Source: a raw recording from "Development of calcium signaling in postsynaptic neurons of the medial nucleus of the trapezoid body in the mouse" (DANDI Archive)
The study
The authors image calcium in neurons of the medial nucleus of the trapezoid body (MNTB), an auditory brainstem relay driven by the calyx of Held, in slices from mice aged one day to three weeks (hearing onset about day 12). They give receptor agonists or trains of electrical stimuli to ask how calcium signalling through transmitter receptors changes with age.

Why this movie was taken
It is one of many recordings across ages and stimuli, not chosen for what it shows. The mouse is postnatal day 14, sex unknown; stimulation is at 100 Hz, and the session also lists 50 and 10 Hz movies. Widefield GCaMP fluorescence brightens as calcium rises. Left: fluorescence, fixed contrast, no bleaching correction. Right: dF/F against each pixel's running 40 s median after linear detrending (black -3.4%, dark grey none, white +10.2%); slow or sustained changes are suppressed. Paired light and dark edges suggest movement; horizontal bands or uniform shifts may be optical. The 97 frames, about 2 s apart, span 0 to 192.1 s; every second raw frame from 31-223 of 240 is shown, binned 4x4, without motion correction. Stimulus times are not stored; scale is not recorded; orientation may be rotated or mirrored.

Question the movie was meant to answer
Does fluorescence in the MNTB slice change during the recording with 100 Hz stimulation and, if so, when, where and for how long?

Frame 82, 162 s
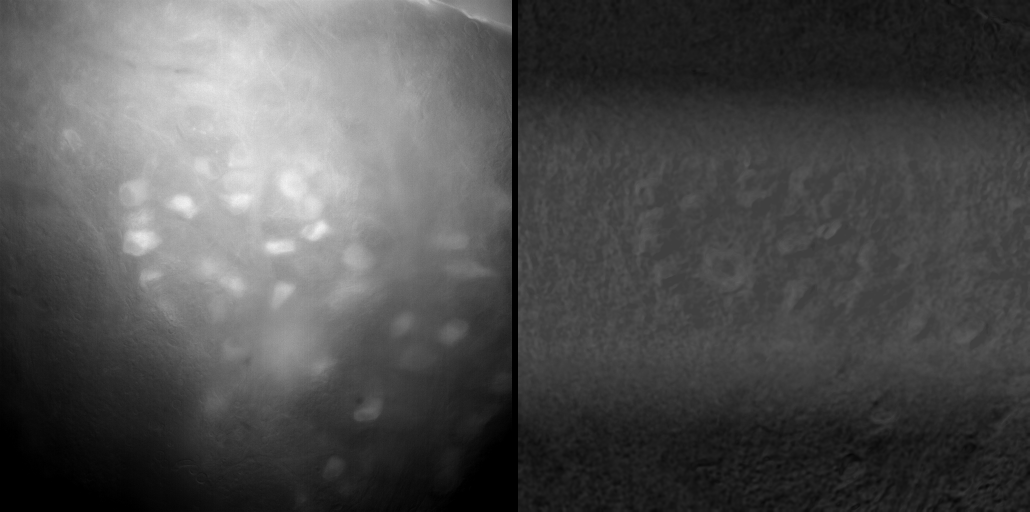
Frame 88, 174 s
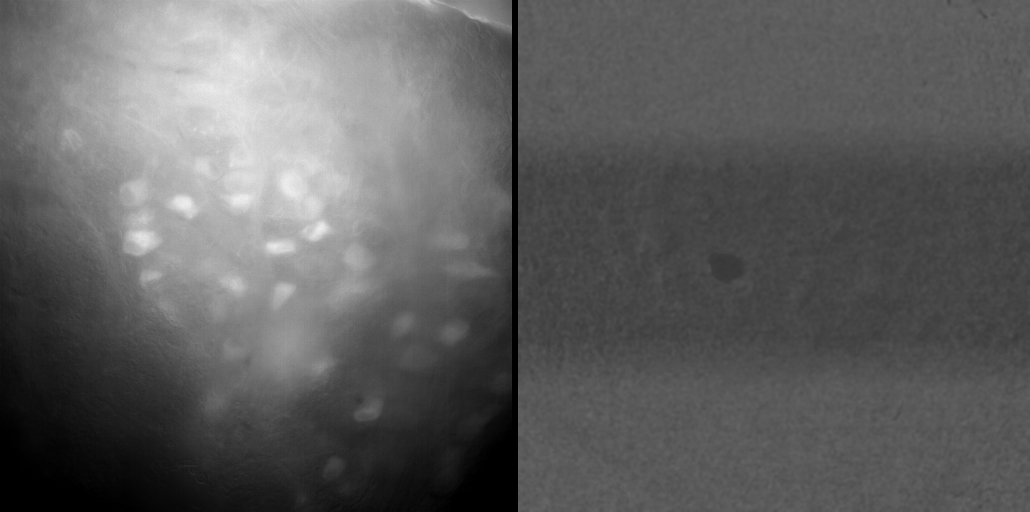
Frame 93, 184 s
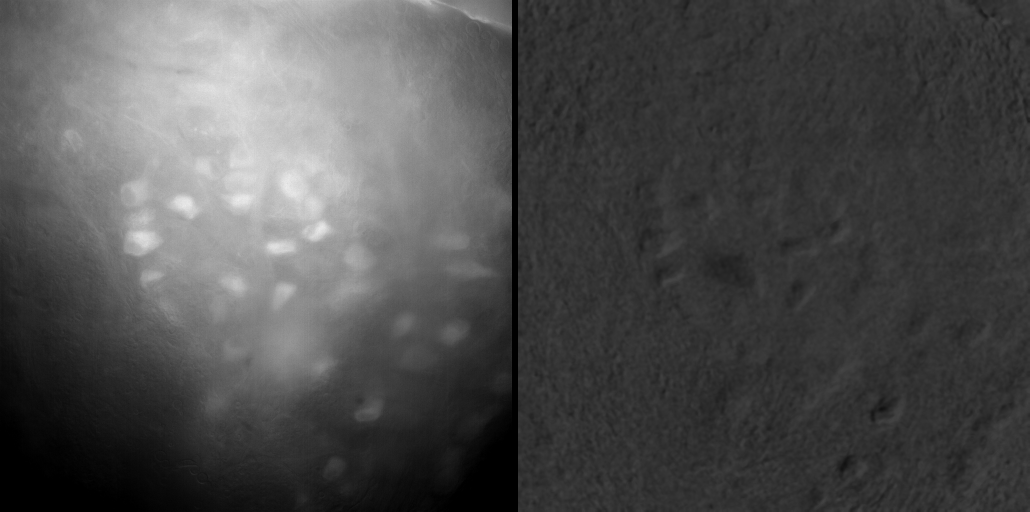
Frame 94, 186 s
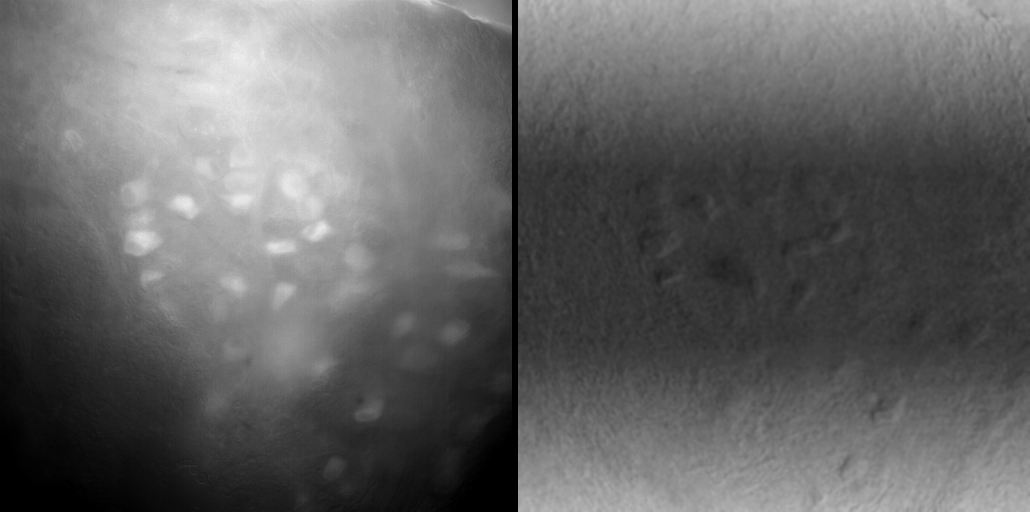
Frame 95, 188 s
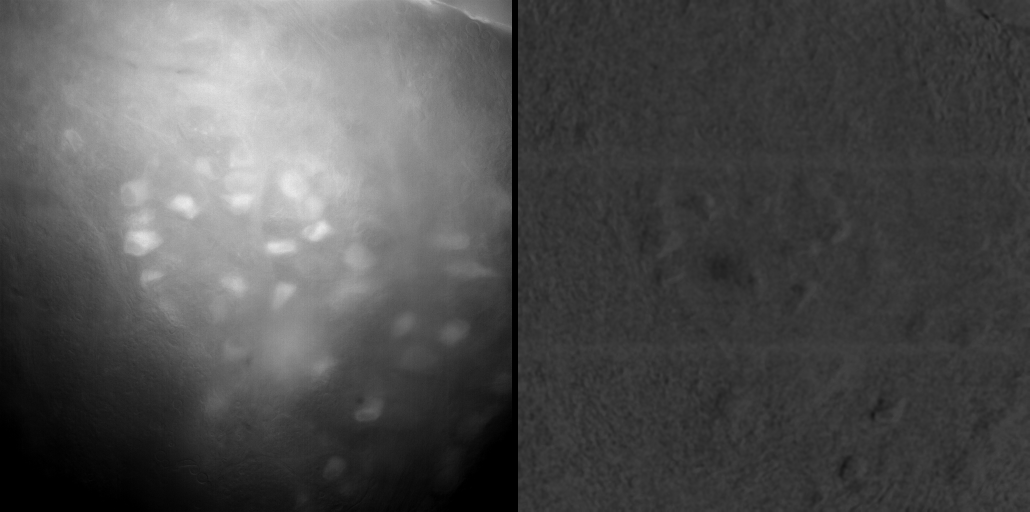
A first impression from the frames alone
One cluster neuron loses its GCaMP signal over about 35 s while its neighbour stays bright. Seen in frames: the soma's excess brightness over nearby tissue is nearly steady to 152 s, falls from about 154 s, reaches half near 168 s and is indistinguishable from background by 188 s. It does not return by 192 s. The adjacent soma keeps its brightness, so bleaching, lamp drift and whole-slice defocus do not explain it. Inference: the decline starts about 60 s after the candidate train episode and as the slice motion of 146-158 s reverses. Delayed activity-related injury, mechanical shear of an already damaged surface cell, a fall from high resting calcium, or this cell moving in depth are all open. A smooth loss over tens of seconds, with no visible leaked cloud, would suit slow membrane leakage with dilution. The sharp dF/F patch and halo come from the running median and are not evidence in themselves. One cell cannot establish a link to stimulation.

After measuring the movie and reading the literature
One slice neuron fades as its glow spreads
In one of six recordings of mouse brainstem slices, a single nerve cell lost most of its fluorescence in about 40 seconds while its neighbours stayed bright, and its fading glow grew wider, which suggests, but does not prove, that the cell broke open and leaked its contents.

One hazy soma in the principal-neuron cluster of this P14 slice goes nearly dark: 1 of 56 soma-like peaks here, and none of about 189 in five other movies. The tests that would settle why (a viability dye, the red tdTomato signal, a z-stack, a later movie) cannot be run from these files, so the cause is inferred.

The soma's excess over nearby tissue drifts down by 23% over 150 s, then falls from 650 to 127 units by 192 s, half gone at 168 s, while the adjacent soma stays near 700. Seven neighbours end at 0.92-1.00 of their pre-loss excess. The fall accelerates over about 15 s, then follows an exponential of about 14.5 s. The observation is confirmed, except that roughly 10-20% of the light remains.

The cell does not dim uniformly. Its centre fades first, and the remaining light widens from sigma 9.65 to 12.4 px as its flux falls to about a fifth. A synthetic uniformly dimming cell kept its width at all six sites tried, which counts against a simple fall of calcium in an intact cell. Defocus is harder to dismiss. A simulated flux-conserving blur reproduced the early widening, and the loss level correlates with slow slice displacement (r -0.89 and -0.72). But the simulation then spread to sigma 16-18 px and left a bright surround of 19-37 units, where the real cell reached 12.4 px and -9 units, and frame-to-frame changes in loss and displacement are uncorrelated. Seven neighbours kept their shape. Light was therefore probably lost, not only spread. Indicator escaping through a failed membrane fits best, at about 55%. No distant cloud and no preceding calcium surge was seen.

Stimulation is an unsupported cause. Loss begins about 55 s after the candidate train at 94-98 s, when this cell rose less than some neighbours, and the cell is present throughout the same slice's 50 Hz movie, probably taken earlier. Apparent drops in rec_16244203 coincide with a slice shift and defocus.

Registration, binning and taking every second frame could not remove one cell and spare its neighbour, though they could hide a brief surge. The parts of the source paper I read average 8-12 in-focus cells and mention no such event. Fluorescence loss at membrane rupture is already an accepted mark of neuronal death (PMC8421388), and lysed neurons that lose their indicator are excluded in culture work (PMC9313431). What is left as new is one timed example in an acute slice: a quality-control lesson more than new biology.

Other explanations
1) Cell sinking, detaching or leaving focus (about 22%). For: the cell is hazy, the slice drifts slowly at the same time, and in a flux-conserving blur simulation at 4 sites sigma goes from about 8.5-9.1 to 12.2-13.3 px by frame 87, close to the real 11.8, with similar centre-first order. Against: by frame 91 the simulation reaches sigma 16.2-17.8 with fitted flux 161-203, versus 12.4 and 96 in the real cell; it leaves the 28-42 px ring 19-37 units brighter at frame 97, versus -9 in the real cell; 7 of 7 neighbours neither dim nor widen. Defocus plus true loss, or a cell carried off along the optical axis, is not excluded.
2) Fall from high resting calcium in an intact cell (about 12%). For: calcium-sensitive indicator, exponential tail, residual light. Against: uniform dimming keeps width constant in 6 of 6 synthetic cells. Different timing in soma and dendrites could mimic widening.
3) Swelling with dilution or quenching without rupture (about 9%): fits centre-first fading, but total light also falls; not separable from leakage here.
4) Bleaching, lamp drift, horizontal bands, display (under 2%): neighbours in the same rows are steady and the loss is in the fluorescence panel.

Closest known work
Nearest: PMC8421388 (GEDI; opened by keyword) states that loss of fluorescence of transfected neurons, indicating plasma membrane rupture, marks neuronal death; its neuron imaging is at 3 h intervals, and it reports that loss of mCherry is not an acute indicator of death in zebrafish. Same: fluorescence loss read as death. Different: culture or larva, hours rather than seconds, no profile. PMC9313431 (opened by keyword) excludes cultured neurons that 'underwent lysis and lost the fluorescent indicator'. Same: indicator loss during live imaging. Different: culture, glutamate, another probe, only an exclusion. PMC10657445 and PMC8720079 (opened by keyword): membrane permeabilisation in non-neuronal cells; mechanism only. PMC13679670 (source, opened): same preparation, no such event in the parts read. Left as new: one example in an acute MNTB slice with its time course and profile.

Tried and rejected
Display artefact, clipping or wrong gamma (rejected). Whole-field defocus or motion as sole cause (rejected: 7 of 7 neighbours steady). Step-like disappearance (rejected). Uniform dimming (6 synthetic sites, does not widen). Flux-conserving defocus (4 synthetic sites: fits early, fails late). Distant leaked cloud (not found). Loss following frame-to-frame displacement (not found, though slow trends correlate). Repeats in five other movies (none). Literature: 9 searches, no report of this event in MNTB slices found. Averaging and excerpting: rigid registration, every second raw frame and 4x4 binning cannot remove one cell and spare its neighbour; the running median affects only the right panel, which was not used. Binning and 2 s sampling could hide a brief calcium surge or a thin cloud.

